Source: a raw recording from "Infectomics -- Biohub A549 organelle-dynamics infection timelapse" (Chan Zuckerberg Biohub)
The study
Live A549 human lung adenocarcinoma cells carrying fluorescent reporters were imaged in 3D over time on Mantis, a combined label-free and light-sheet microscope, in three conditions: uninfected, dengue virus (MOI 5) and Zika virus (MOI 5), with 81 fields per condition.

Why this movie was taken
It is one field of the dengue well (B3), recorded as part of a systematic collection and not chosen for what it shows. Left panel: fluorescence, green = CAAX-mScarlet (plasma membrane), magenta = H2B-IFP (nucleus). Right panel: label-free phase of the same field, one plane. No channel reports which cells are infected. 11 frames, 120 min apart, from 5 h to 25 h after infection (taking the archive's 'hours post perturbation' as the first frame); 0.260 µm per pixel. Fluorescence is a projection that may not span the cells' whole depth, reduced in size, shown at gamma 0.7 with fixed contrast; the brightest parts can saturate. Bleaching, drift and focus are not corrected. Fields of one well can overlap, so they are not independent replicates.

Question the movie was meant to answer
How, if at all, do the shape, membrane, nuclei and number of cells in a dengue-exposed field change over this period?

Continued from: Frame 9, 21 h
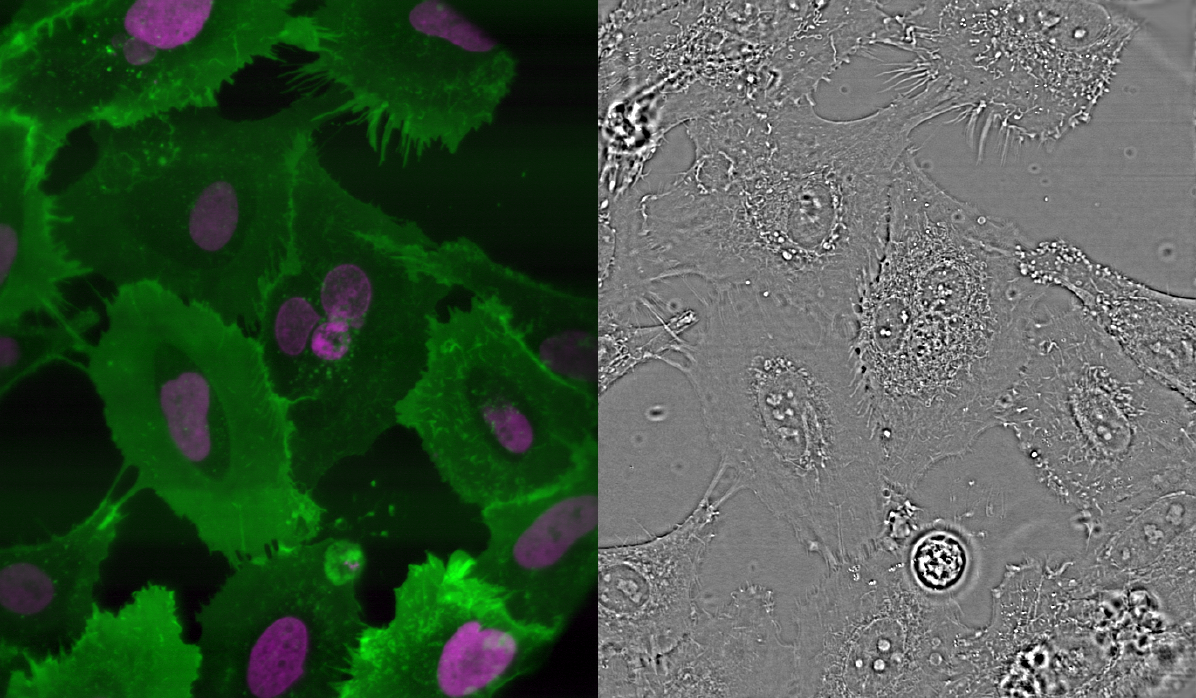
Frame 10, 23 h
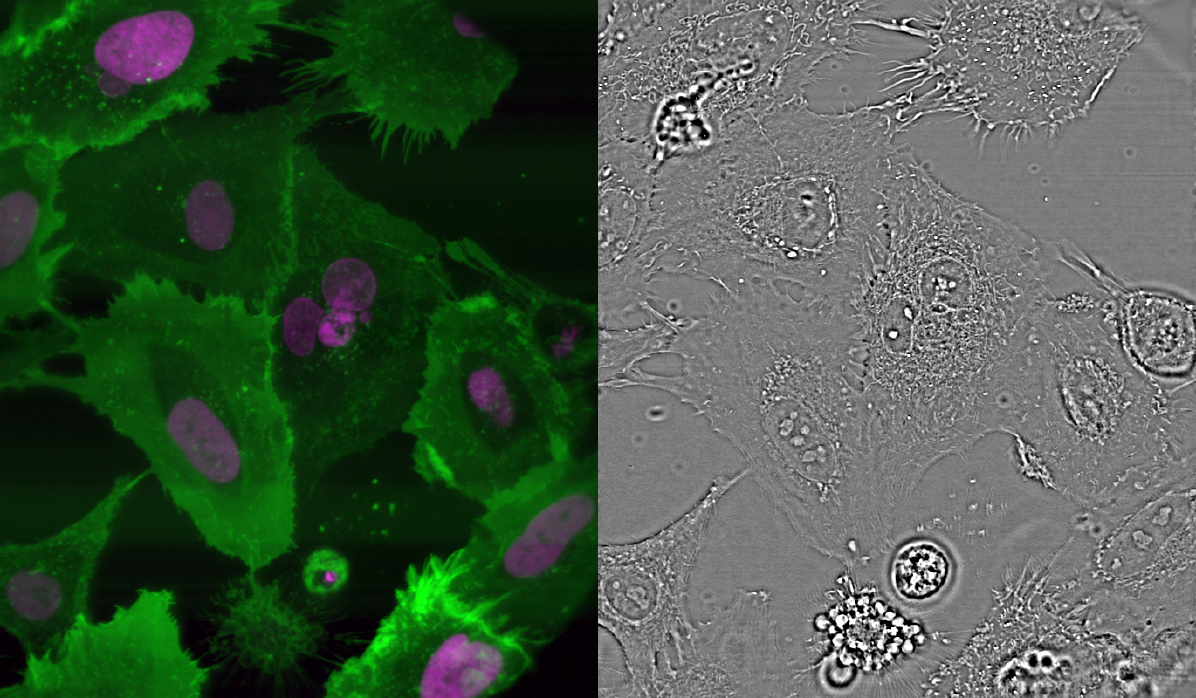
A second cell is now collapsing, probably by apoptosis. The lower cell, which was flat with a smooth oval nucleus and touched the corpse at 21 h, has contracted into a cluster of refractile blebs on a mat of radial CAAX-positive retraction fibres. Such blebbing typically reflects actomyosin contraction tearing membrane from its cortex. Its H2B is not visible, perhaps because the raised body lies outside the imaged depth, so nuclear fragmentation is unconfirmed. A thin CAAX tether still joins it to the left cell.

At the right edge, another cell has very probably entered mitosis. It has rounded up behind retraction fibres with a smooth, unblebbed outline, and its H2B has condensed into a small irregular plate of about 35 µm², where the flat nucleus covered about 200 µm² at 17 h. The chromatin is one connected mass rather than scattered globules, which fits prometaphase or metaphase better than death.

The older corpse persists with a compact H2B spot, brighter than before, so the chromatin loss I suggested at 21 h was probably partly a depth effect. The left cell's nuclear notch has smoothed out, so it was reversible.

Two collapses close together late in infection are compatible with dengue cytotoxicity, but one field without an infection marker cannot show it.

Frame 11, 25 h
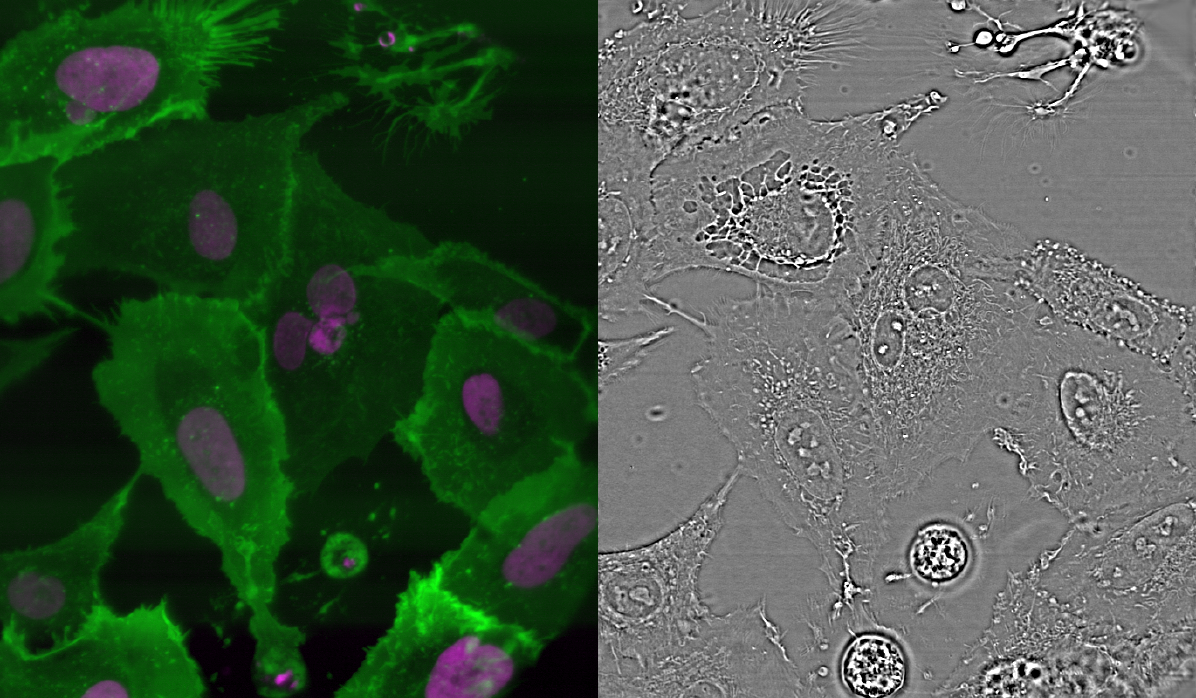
A third cell has died: the top-right cell, still spread at 23 h, has collapsed into a blebbed body on branching CAAX-positive retraction fibres. Its H2B lies nearby as small globules, one with chromatin pushed into crescents at its rim, as in apoptotic nuclei. The lower cell has gone from blebs to a smooth sphere with a compact H2B clump, which strengthens apoptosis. The left cell has drawn out a process that touches this corpse; engulfment is not shown.

The rounded right-edge cell has divided, most likely. A flat cell with nucleoli now occupies its place, with a smooth nucleus of about 126 µm², roughly 60% of the pre-rounding area. That fits one daughter, with its sister probably beyond the field's edge. So at least one cell here still completes mitosis late in the period.

The cell above the left cell has developed large clear vacuoles around an intact nucleus within two hours; at 23 h it had only small granules. They lack obvious CAAX outlines, so swollen ER or endosomal compartments are possible. In other work, Zika virus causes massive vacuolation with ER changes (PMC7508361), but stress can too.

Three deaths since 17 h, amid cells with intact nuclei, are compatible with dengue cytotoxicity; without infection markers, the cause stays open.

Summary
A549 cells move by extending lamellae, forming and breaking contacts, and pulling against adhesions. CAAX-mScarlet shows the resulting margins and retraction fibres, while H2B-IFP shows nuclei bending and recovering as cells are squeezed. From 5 to 17 h this remodelling dominated: cells exchanged neighbours, a deeply notched nucleus relaxed, and a spindle-shaped cell spread and then narrowed again. Throughout, one large central cell kept two intact nuclei beside a clumped H2B mass, with small CAAX puncta around it from the start and larger patches only at 17–19 h.

Death was first clearly caught at 19 h, when a lower cell shrank with fragmented chromatin; it was a smooth corpse by 21 h. Its neighbour blebbed at 23 h and became a sphere with condensed H2B by 25 h, when the top-right cell had also collapsed. These forms fit apoptosis, though no caspase or membrane-permeability reporter confirms it. A right-edge cell rounded with condensed, plate-like H2B at 23 h and was followed at 25 h by a flat cell with a smaller nucleus, most likely a division with one daughter out of view. Dengue replication could have advanced meanwhile but was not reported.

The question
Partly. The movie shows what changed, but not whether dengue caused it. Shape and membrane edges turned over continually (5–17 h), without a shared new form; late changes were confined to individual cells. Most nuclei stayed smooth and intact through 25 h; clear fragmentation or condensation accompanied the collapsing cells, apart from the probable mitosis. Three resident cells were lost (19, 23–25 and 25 h), and a fourth may have collapsed or left at top left by 17 h. Intact nuclei in view went from about 14 to about 12, but cells also crossed the field's edges. In three uninfected fields of the same experiment, nuclei rose from roughly 12–23 to 30–32, with several mitoses and no clear fragmented corpse in the frames examined; two other dengue fields began sparser and also gained nuclei, from roughly 8–11 to 13–20. So this field did not show the growth of the uninfected fields, but starting density differs and each condition is one well. Late deaths are compatible with dengue cytotoxicity, but infection was unmarked. H2B in one tracked, intact nucleus fell by about 70%, so reporter dimming is probably largely bleaching.

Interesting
1. The central cell carried clumped H2B beside intact nuclei for 20 h. Relative to those nuclei the mass stayed about 2.1–2.6 times as bright, with no measurable loss. It may be an engulfed nucleus that is digested very slowly or not at all, or the cell's own damaged chromatin. Persistence is certain; engulfment is possible but untested. LAMP1 and LC3 labelling, a pH-sensitive dye and 3D reconstruction could show whether an acidified membrane encloses it.

2. At 25 h one cell had large clear vacuoles around an intact nucleus, where only small granules appeared at 23 h. They lack obvious CAAX outlines, so swollen ER is possible, but endosomal or stress vacuoles remain alternatives. The vacuolation is clear; its origin and link to dengue are uncertain. ER and endosomal markers with NS3 or dsRNA staining would test both.

3. The first two clear deaths occurred in adjoining cells, and the second cell touched the first corpse beforehand. Death signals or local viral spread could link them, but with two cells, chance is plausible and confidence is low. Spatial statistics across independent infected and uninfected wells, with a live infection reporter and caspase sensor, could test this.

